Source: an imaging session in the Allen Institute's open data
# When the mouse stops drinking, motor cortex changes which cells are active

A thirsty mouse was given a water spout driven by one neuron in her motor cortex. The spout reached her 153 times, and 48 times she did not take the water. Those lapses are the most informative part of this session, because the upper layers of motor cortex did not fall silent during them. A few continuously active cells dimmed over tens of seconds, while the many sparsely firing cells around them fired more often. When she did drink, a third group of just six cells carried most of the response.

The neuron that drove the spout belonged to the sparse majority. It fired more once the task was made harder, which could be learning. But most of its neighbours later sped up too, and its extra firing was not aimed at the trials. This session shows how behavioural state moves a cortical circuit when the task asks very little of it.

## The circuit and the experiment

Layer 2/3 of motor cortex combines input from sensory cortex and thalamus and passes its output to deeper layers and other areas. Most of its neurons are excitatory and fire sparsely. A minority are inhibitory, and many of those fire almost continuously. In other mice trained on this kind of brain–computer interface, a chosen layer 2/3 cell roughly doubled its activity within 40 trials while most neighbours changed little (Daie et al., 2026, preprint).

Here, two-photon calcium imaging followed 43 hand-picked cells, 150 µm deep in the primary motor cortex of a four-month-old female. She carried a Cas9 transgene, which marks no particular cell type. Her training history and any gene editing are not documented. About 100 seconds of rest preceded 180 trials in 37 minutes.

Each trial began with a tone. Whenever the fluorescence of the chosen cell, the conditioned neuron, exceeded a threshold, the spout advanced, and it moved faster the brighter the cell was. It had to travel 7 mm within 10 seconds, and a lick within 2 seconds of its arrival released water. Only licks that touched the spout were detected. The gain between cell and spout was lowered after trials 58 and 72, ending 30% below its starting value.

The cells fell into three descriptive groups. Thirty-three **sparse cells** produced brief calcium transients, probably short bursts of spikes, about seven times a minute. Four **tonic cells** wandered smoothly up and down with few distinct transients. Six **lick cells** responded strongly to drinking. These names describe activity and do not identify cell types.

Licking shifted the brain by about 4 µm, enough to fake a response in some cells. Response sizes below are percentage changes in fluorescence after removing estimates of that movement and of the background glow shared by all cells.

## 1. The conditioned neuron sped up but was never timed to the trials

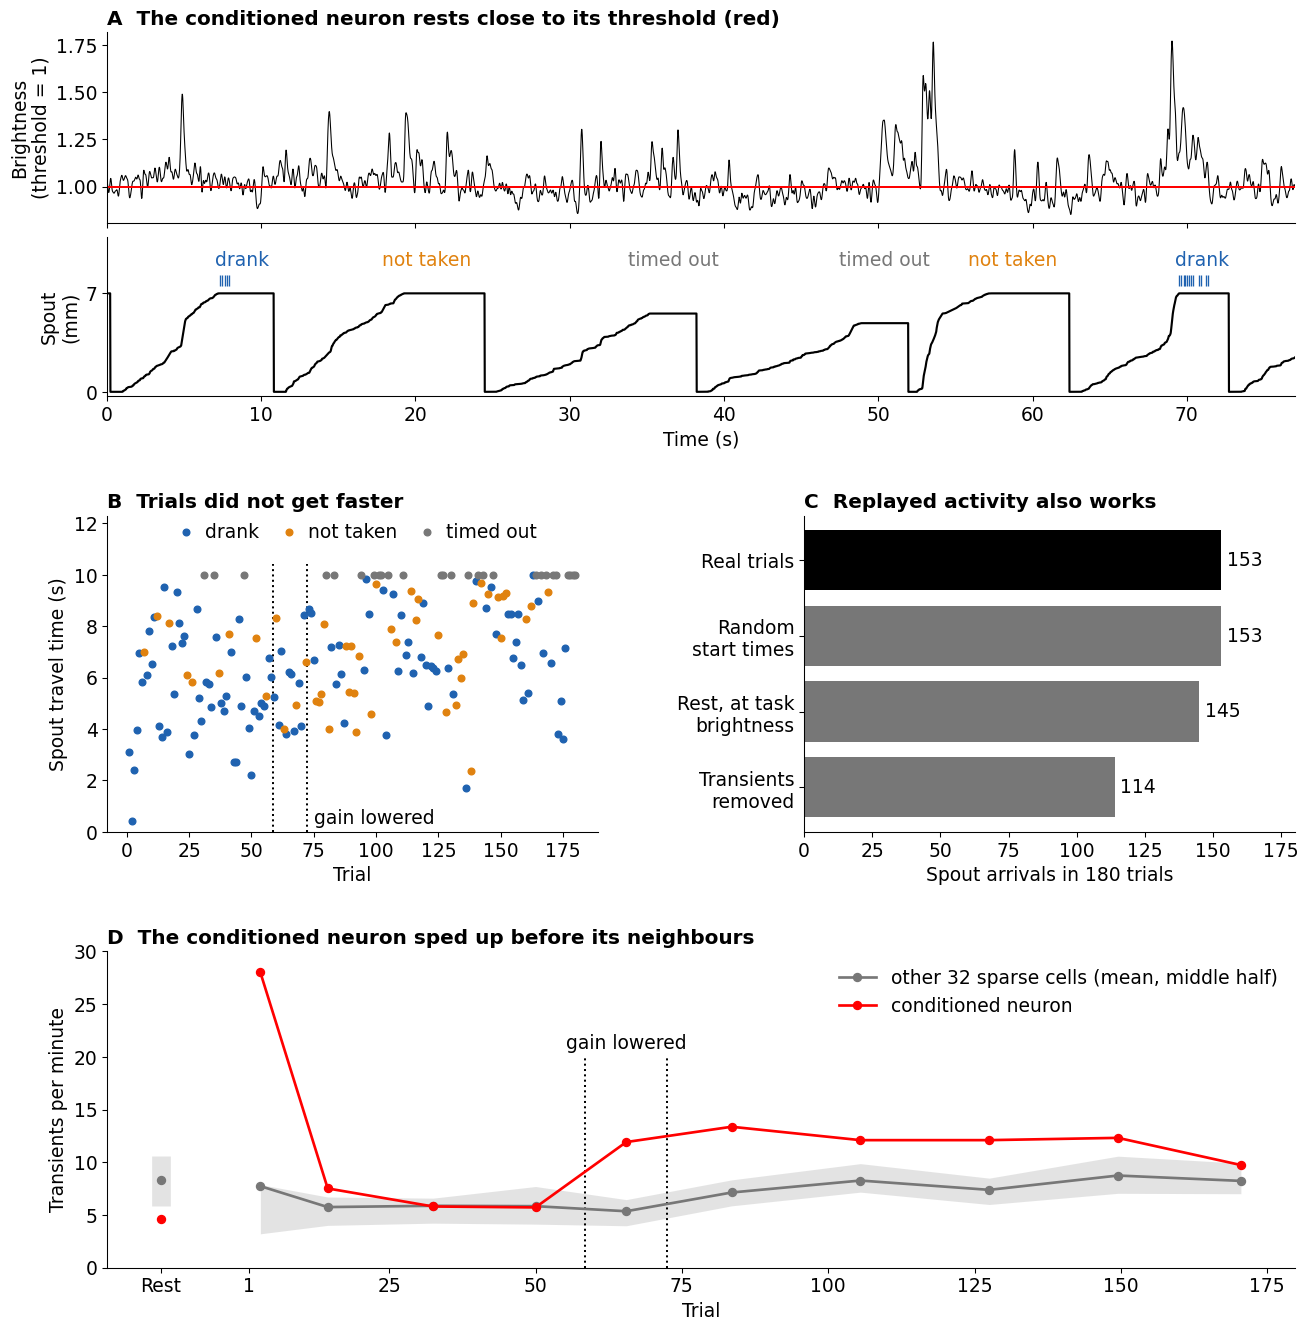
The conditioned neuron did control the spout: its fluorescence predicted travel times with a correlation of 0.97. But the threshold sat inside the cell's resting noise and was exceeded 60% of the time. The spout therefore crept forward almost constantly, with occasional jumps from transients (panel A). About 70% of its travel occurred outside detectable transients.

The spout arrived on 85% of trials, and this needed no timing from the cell (panel C). Replaying the same activity from random start times also gave 153 arrivals (95% range 144–162). Resting activity from before the task, scaled to the same baseline brightness, would have given about 145. Even with its transients removed, the cell would have delivered about 114.

Travel times did not shorten over the first 58 trials, and they lengthened after the second drop in gain (panel B). At a constant gain, the first and last 60 trials would have averaged 6.1 and 5.8 seconds, a difference within chance. However, the cell's baseline dimmed by about 2.5%, and without that drift the late trials would have been about a second faster than the early ones.

Its firing did change (panel D). The transient rate rose from 7.1 a minute before the gain changes to 11.7 afterwards. Of the other 32 sparse cells, 26 also sped up, and this proportional increase ranked near the middle. But the early figure includes a flurry in the first five trials. The cell then settled at about 6 a minute and stepped to about 12 between the two gain changes, while its neighbours stayed at 5–6. It ended at more than twice its rate in the brief rest period, whereas they merely returned to theirs.

The step could be an adjustment to the harder task, although one step in one cell may be coincidence. It brought no timing. The cell did not respond to the tone, and late in the session it fired no more during trials (10.9 a minute) than between them (12.9).

One possible reason is a weak link between bursts and reward. In the mice of Daie and colleagues, brief bursts drove most of the spout's travel in the last second before reward. Here that second typically contributed 18%. A reward that usually comes whether or not a cell bursts gives the circuit little reason to time its bursts.

## 2. Late in the session, sparse cells fired more the longer the mouse went without licking

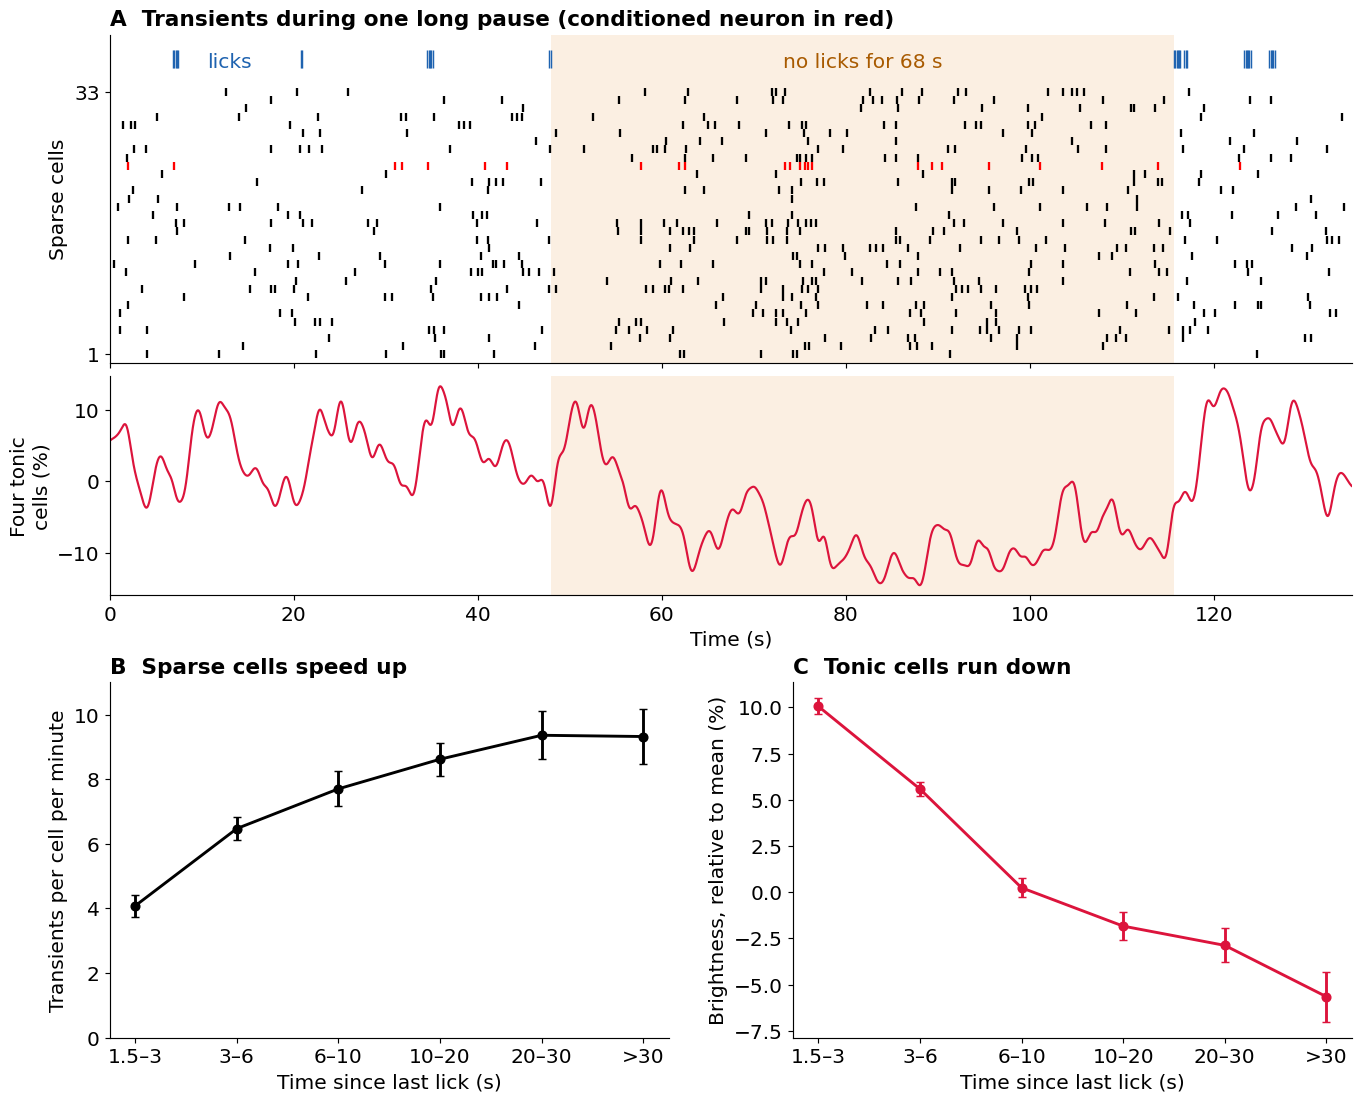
The mouse's interest in the spout declined. She left 19% of arrivals untaken before the second gain change and 42% after it. Gaps of more than 20 seconds between licks occurred twice in the first 15 minutes and 24 times in the remaining 23 minutes. The longest lasted 83 seconds. Some gaps were forced by timed-out trials, and others spanned several arrivals that she passed up.

During this later period, the sparse cells fired about 7 transients per cell per minute around licking and were quietest 1.5–3 seconds after the last lick, at 4.1. Their rate then climbed for about 20 seconds and levelled off at 9.3 (panel B, with standard errors). A more conservative comparison skips the first dip. From 3–10 seconds after a lick to more than 20 seconds after, the rate rose from 7.1 to 9.3, and 28 of the 33 cells rose (p < 0.001 against time-shifted activity).

The effect remained when only periods of spout approach were compared (7.0 against 8.8, p = 0.02), so trial phase does not account for it. It was also present in uncorrected fluorescence, and imaging noise and focal depth were the same in both conditions. The conditioned neuron moved the same way, from 9.7 to 13.2, although that one cell's change was not significant.

The sparse cells sometimes fired in loose volleys, as in the especially clear pause in panel A. At least 16 of the 33 fired within the same two seconds in 9 of 198 windows during long pauses. Independent cells firing at the same rates would have produced about one such window.

A plausible cause is falling arousal. Cholinergic and noradrenergic input to cortex is known to rise and fall with waking state (Reimer et al., 2016), and drowsy cortex tends towards shared, burst-like firing. Calcium imaging favours bursts, so these cells may have regrouped their spikes without adding any. No pupil measurement was available, and arousal remains an interpretation.

Pauses are also not the whole explanation for the rise across the session. At the same 3–10 seconds after a lick, sparse cells fired 5.1 transients a minute early on and 7.1 later, and the early rate did not climb as the gap lengthened. During rest before the task they fired 8.2. Eager drinking early in the session may be the unusual state, one that holds these cells below their resting rate.

## 3. Four tonic cells ran down as the sparse cells sped up

The tonic cells followed the opposite course (panel C above). They brightened after drinking and together stood 10% above their mean shortly after licking ended. They crossed the mean at 6–10 seconds and were 6% below it after 30 seconds. Between the 3–10 second window and the long pauses, each of the four dimmed, by 4% to 12%. The sparse cells' average brightness changed by only 0.1%, so the field as a whole was not darkening.

The opposition also held from one five-second stretch to the next. Tonic brightness and sparse-cell rate correlated at about −0.5 in lick-free periods late in the session. That figure depends on removing the shared background, and without that step it was only −0.19.

Smooth, continuously varying calcium is what one expects of a neuron with a high firing rate, so the tonic cells may be inhibitory interneurons. It is tempting to conclude that their decline releases the sparse cells. The timing does not support this, because sparse-cell firing tended to lead the tonic dips by about a second. Slow calcium clearance in tonic cells could hide the true order, but a common input that pushes the two groups in opposite directions fits just as well.

Neither group clearly foretold the mouse's next choice. Once time in the session and the previous outcome were allowed for, their activity 1–4 seconds before an arrival did not reliably distinguish drinking from ignoring the spout. They reflected how long ago she had licked better than whether she was about to.

## 4. Six cells responded to drinking and barely to the spout's arrival

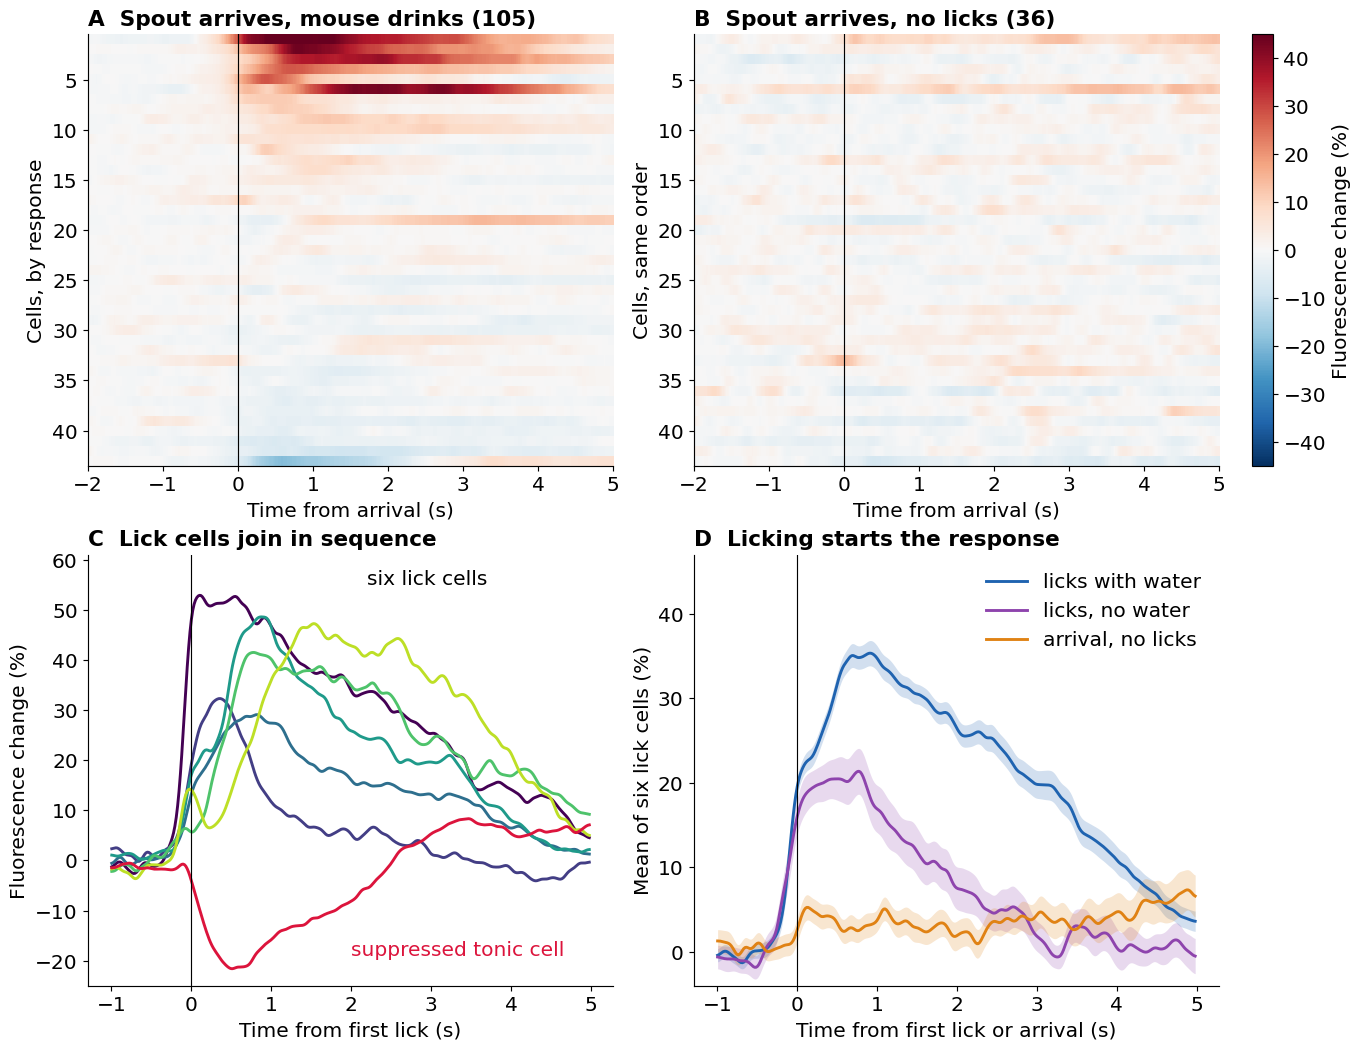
On 36 arrivals the mouse made no lick from 1.5 seconds before to 2.5 seconds after. The spout stopped at essentially the same place as on rewarded trials, so these arrivals separate reaching the goal from acting on it.

When she drank, about a dozen of the 43 cells brightened reliably by at least 5% in the first second, and two or three dimmed by as much (panel A). The six lick cells rose by 19–48% and supplied 70% of the summed increase, or half if the shared background is left in. The same six came top in odd and even trials. They averaged 30% when she drank, under 4% when the spout arrived and she did not lick (panel B), and about zero when a trial timed out. The gap was just as large when only late trials were compared.

Brain movement cannot explain the group's response. Three of the six changed by no more than 5% when displaced by a typical lick-sized shift, yet they rose by 26–37% during drinking. The conditioned neuron, by contrast, had no drinking response once movement and background were removed.

The lick cells all began to rise around first contact but built up at different speeds (panel C). The fastest reached half its peak about 0.1 seconds before the tongue touched the spout. Two more did so at about the moment of contact, two at 0.35 seconds and the last at 0.8 seconds. The two fastest were also the most sensitive to movement, changing by about 20% per shift, so their timing is the least secure. They lead the water and could carry a motor command or a copy of one. The tongue is already moving before contact, though, so they could also be receiving feedback from the movement.

## 5. Licking started the response, and it lasted longer when she drank

The mouse also made 36 bouts of licking that earned nothing and were well separated from any earlier reward. In their first 0.4 seconds the lick cells rose by 19%, close to the 24% seen with water (panel D above). The onset of the response therefore does not need reward.

The later part differed. From 1.5 to 3.5 seconds after the first lick, the cells stayed 24% above baseline with water and only 5% above without it. But she was licking during that window after 64% of rewards and only 14% of dry bouts. Extra licks account for half or more of the gap.

Among short bouts with no later licks, the plateau was 15% with water against 7% without, but the rewarded bouts still held more licks (4.3 against 3.1). Among bouts of three to five licks it was 15% against 11%, a difference within chance (18 and 12 bouts). An effect of water itself is therefore uncertain.

The response did outlast the licking. On 33 rewards when she stopped within about a second, five of the six cells stayed above half their peak until 1.6–2.7 seconds. Transients in the sparse cells decayed within a fraction of a second, so this tail may reflect continued firing. Several cell types in motor cortex are known to respond to reward (Lee et al., 2022), and it could be such a signal. A simpler guess is that it follows swallowing and jaw movements, which the lick sensor cannot see.

## 6. One tonic cell opposed the lick cells, and the arrangement existed before the task

One tonic cell was sharply suppressed by licking. It fell on 102 of 105 rewards and bottomed out 22% below baseline half a second after the first lick, about half of which was visible before background removal. It then overshot by about 6% at 3–5 seconds. Unrewarded licks suppressed it too, by 12% over the first second against 17% with water. Unlike most cells, it also dipped modestly when the spout arrived and was ignored (6%), and when the spout withdrew after unrewarded trials (4%). It may sense the moving spout or follow small facial movements.

In whisker cortex, parvalbumin interneurons fire less on trials when a mouse goes on to lick, and inhibiting them improves detection (Sachidhanandam et al., 2016). This cell could be a similar brake. However, its fall reached half depth about 0.2 seconds after the fastest lick cell had risen, so there is no evidence that it opens the way for licking.

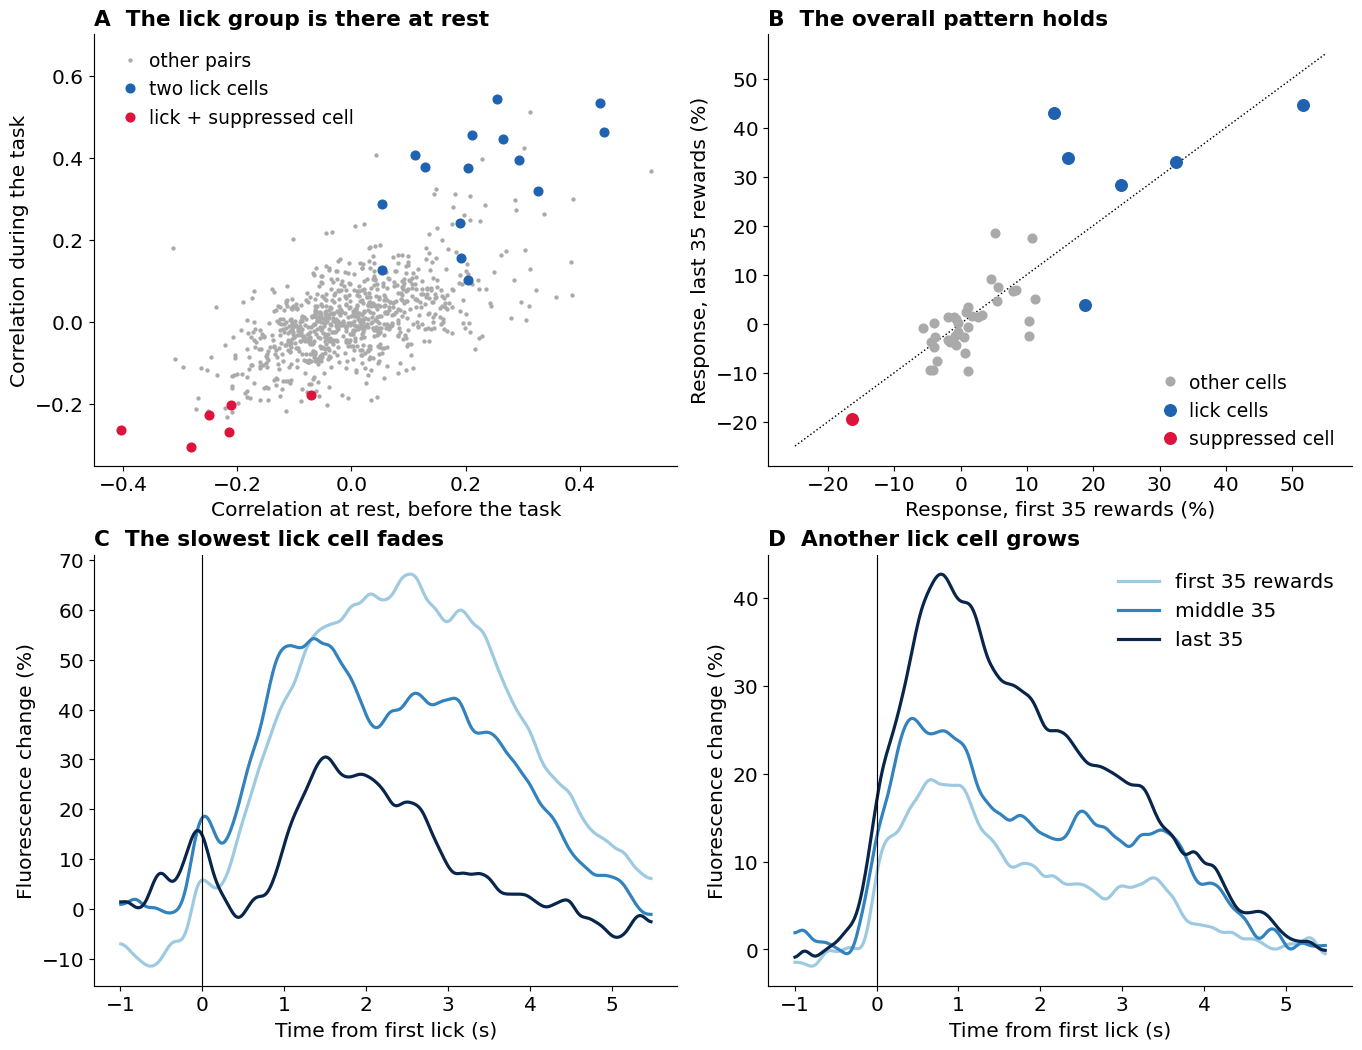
The same relationships were present during rest, before the day's first trial (panel A). All 15 pairs of lick cells were positively correlated, averaging 0.22, while other pairs averaged zero (0.24 against 0.14 with the shared background left in). With background removed, none of 10,000 random sets of six cells was as tightly linked. The suppressed cell already ran against the group, with a correlation of −0.39 to their mean. Across all 903 pairs, correlations at rest resembled those during the task (r = 0.61).

Drinking thus recruited a group that already fluctuated together, through shared input or connections among its members. Unobserved mouth movements at rest could supply that input, although the lick cells stayed correlated (0.19) in the periods when the brain moved least.

## 7. The lick group persisted while its members changed strength

The pattern of first-second responses across all cells was similar for the first and last 35 rewards (r = 0.84, panel B). The later plateau was less stable (r = 0.63), with two lick cells fading and two growing. Over successive thirds of the rewards, the slowest cell's plateau fell from 61% to 42% to 19% (panel C). Another cell's grew from 8% to 14% to 23% (panel D). The other two went from 38% to 23% and from 25% to 39%.

Licking also declined, from about 12 licks per reward in the first third to 7.5 in the last, and the estimated focal plane drifted during the final ten minutes. With both allowed for, neither fading trend was significant. Both increases survived (r = 0.41 for the cell in panel D, whose growth began before most of the drift). Growing satiety or a changing style of drinking could shift the balance of input among these cells. Nothing here requires synaptic learning.

## What this session adds

This is one session in one mouse, with a small, chosen sample of cells. Within it, layer 2/3 worked on two timescales. Over a few seconds, drinking engaged a small, pre-existing group and suppressed one tonic cell. Over tens of seconds without licking, tonic cells faded and sparse cells fired more.

The slower change matters for any attempt to train a single neuron. The conditioned cell's transient rate rose by about 60% here, but most of its neighbours also sped up while the mouse was taking the water less and less often. Its earlier step hints at something specific to that cell, yet its firing never became timed to the task. More activity in a rewarded neuron has to be judged against nearby cells and the animal's state.

